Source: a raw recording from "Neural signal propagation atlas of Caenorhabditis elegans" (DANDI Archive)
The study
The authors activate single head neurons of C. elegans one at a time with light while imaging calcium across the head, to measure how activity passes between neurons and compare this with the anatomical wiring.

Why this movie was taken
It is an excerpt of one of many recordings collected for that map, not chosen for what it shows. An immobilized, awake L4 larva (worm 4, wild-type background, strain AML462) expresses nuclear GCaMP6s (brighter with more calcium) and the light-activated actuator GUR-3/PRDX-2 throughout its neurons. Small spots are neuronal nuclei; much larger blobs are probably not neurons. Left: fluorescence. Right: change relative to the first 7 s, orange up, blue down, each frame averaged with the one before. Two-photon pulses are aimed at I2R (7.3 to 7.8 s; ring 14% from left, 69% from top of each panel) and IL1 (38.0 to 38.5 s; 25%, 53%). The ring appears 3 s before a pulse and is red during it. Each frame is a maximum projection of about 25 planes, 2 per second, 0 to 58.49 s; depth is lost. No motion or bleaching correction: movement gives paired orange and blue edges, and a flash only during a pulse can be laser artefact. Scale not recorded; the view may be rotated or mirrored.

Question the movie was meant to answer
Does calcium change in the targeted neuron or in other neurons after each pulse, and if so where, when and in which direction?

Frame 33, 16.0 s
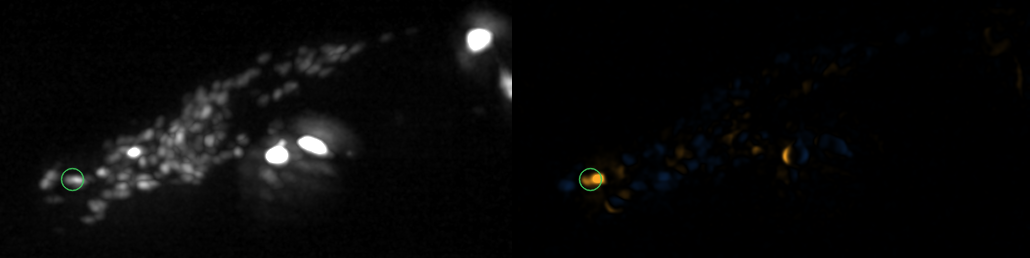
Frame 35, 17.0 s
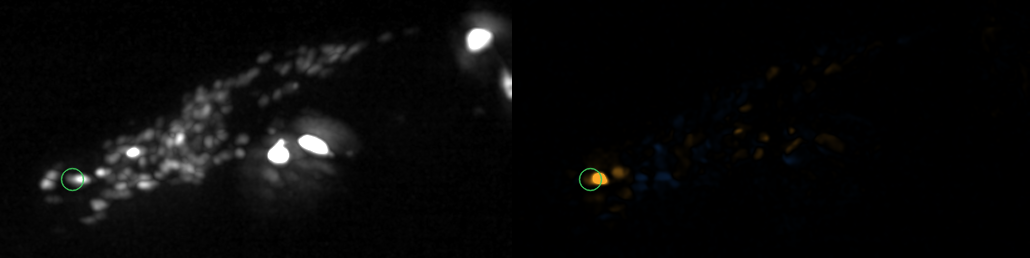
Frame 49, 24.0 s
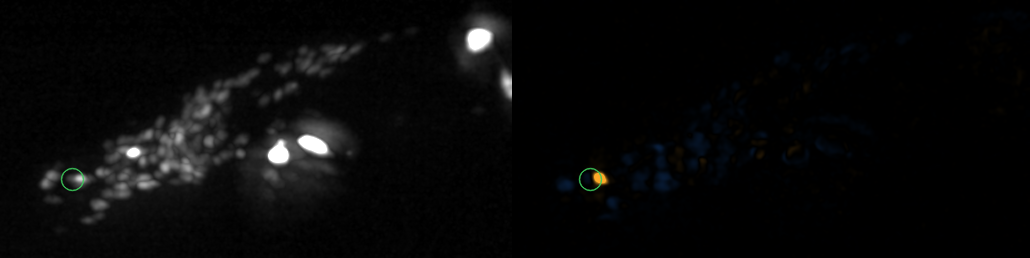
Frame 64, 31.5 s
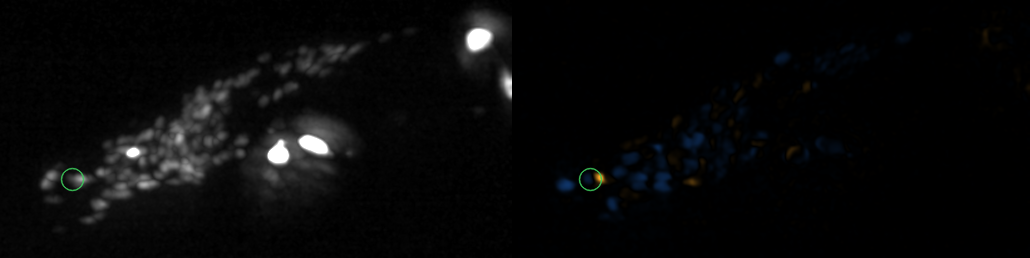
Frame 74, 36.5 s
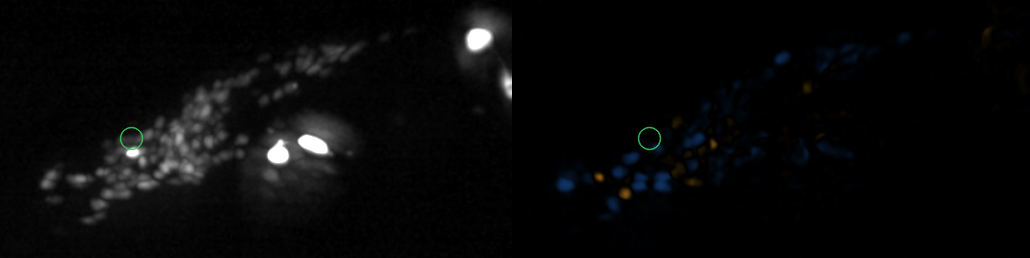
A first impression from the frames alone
A cell beside I2R switches on about 6 s after the pulse and stays on for roughly 20 s, outlasting I2R itself. Frames: I2R brightens from 7.5 s, peaks at 8.5 to 9.0 s and is mostly dim by 13.0 s. A separate source beside it appears by about 13.5 s, is very bright at 15.0 s, stays near the display ceiling from 16.5 to 26.5 s, and shrinks through 30.0 to 36.5 s. I2R's weaker glow is visible next to it at 15.0 to 16.5 s, so this is probably not one nucleus moving. Known: most worm neurons are graded, and neuropeptide signalling can act over seconds. Inference: this could be a delayed, self-sustaining plateau in a pharyngeal partner of I2R (possibly I2L), slow peptide recruitment, or a spontaneous event. A response several times longer than its putative trigger would mean the receiving cell stores the input rather than relaying it. One trial cannot establish a link, and saturation hides the true peak.

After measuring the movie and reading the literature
Laser-adjacent worm neuron switches on late, stays on
In one trial in one worm, a cell right beside a laser-stimulated throat neuron lit up about five seconds late and stayed bright about four times longer than the target, but 9 of 11 other pulses gave equally late, long responses at the aim point, so the light may have hit this cell directly.

The cause of this event is untested: the cell is unidentified, depth is lost, and only one I2R pulse is available. What is seen is clear. A half-second pulse aimed at I2R brightens it at once; about five seconds later a separate nucleus beside it turns on. Fitted centres are 9 px apart, drift is below 1 px, and two fixed sources beat one moving source in all nine frames tested. I2R is above half maximum for 3.5 s, the neighbour for 15 s. Display saturation makes its peak a lower bound. I2R fades more slowly than first reported, exceeding 10% until 17.75 s.

Could processing have produced it? Maximum projection merges depths and can hide whether the laser spot lay in the neighbour's plane. Frame averaging shifts timing by half a second at most. Bleaching would dim cells, not brighten one. None of these makes a 15 s plateau.

Does the neighbour store a signal from I2R? Leaving out the pulse in question, 9 of 11 pulses across six worms gave a sustained rise within 8 native pixels of the aim, against 0.22 expected elsewhere. Their onsets, 2.9 to 7.0 s, and long durations bracket the neighbour's. Late plateaus at the aim are therefore common in these excerpts, and delay alone does not imply a network. During the pulse, the frame also contains a brief extra signal at the neighbour's position: 40 counts against a baseline SD of 4, gone in the next frame, and clear in only this one of eight directions around I2R. This suggests the light touched the cell. Direct, slow activation is my best explanation, about 55%.

Several results point the other way. Six of eight neighbours of responding nuclei elsewhere showed no plateau, so the spot usually spares nearby cells; the authors report the same. The single other adjacent plateau was in a movie with visible movement. Three of the nine late responders were off-centre, which could be aiming error. I2R responded immediately, so not all direct responses are slow. The flash evidence is one frame. Three other nuclei near I2R also rose by 0.4 to 0.85, as spreading activity might produce. Propagation from I2R keeps about 30%, and a spontaneous event 8%; no unstimulated recording was available.

The nearest paper is the source, PMC10632145, which reports averages and variable responses; the passages read do not describe this event. TWISP (PMC11228852) describes GUR-3 transients as similar in time course to odour responses, which does not obviously predict several-second onsets. What remains new is a single event and a caution. Single-plane traces over all I2R pulses, compared with pulses deliberately offset from I2R, would decide.

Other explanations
(a) Delayed propagation from I2R (gap junction, synapse or peptide), about 30%. FOR: follows a strong I2R response; three other nuclei nearby rise at 10-16 s; 6 of 8 neighbours elsewhere stay without a plateau, so the spot usually spares them; downstream shapes vary in the paper; I2 is wired to M1, though this cell is unidentified. AGAINST: one trial, flash-frame overlap, and a time course like 9 nuclei or sites at laser aims.
(b) Spontaneous event, about 8%. FOR: sustained rises occur far from the aim (26 of 1,004 nucleus-pulse tests, a check, in which the rec_16073110 rings were misplaced). AGAINST: rises near aims follow the pulse (0 of 12 when times are swapped). Recordings without stimulation were not available.
(c) Movement, focus or unmixing of one nucleus, under 3%: against it are the two-source fits and small drift.
(d) Peroxide diffusing from the lit cell or another cause, about 4%: untested; the GUR-3 mechanism is debated.

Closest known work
Nearest: PMC10632145 (opened). Same recording and method, aggregate map, variable kernels, neighbour test. Left as new: only the description of this one event and the count of late responses at aims in six excerpts.
PMC11228852, TWISP (opened): same actuator; says GUR-3-evoked transients have rise and fall times similar to odour responses; a word search found no several-second delay discussed. My late onsets sit awkwardly with that statement.
PMC9521893 (opened, passages): I2 and PHA peroxide sensing through PRDX-2; not the neighbour.
PMC8331187 (opened, passages): I2 has electrical and chemical synapses with M1 and can weakly activate it; gur-3 reporter also in M1 and MI.
PMC7704255 (not opened, abstract only): plateau potentials in ASE and RMD.

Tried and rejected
One moving source. Drift. Intensity alternation between sweeps, handled by two-frame averaging. A first list of large changes included the drawn ring itself at (132,127). The first near/far count misplaced the rec_16073110 rings; redone after viewing the layout. My first count of 10 of 12 pulses included the event under test and is replaced by 9 of 11 without it. Flash frame as a scaled copy of baseline (R2 0.867) fits worse than I2R plus neighbour (0.949). Searches for delayed off-target two-photon responses in worms found nothing direct.

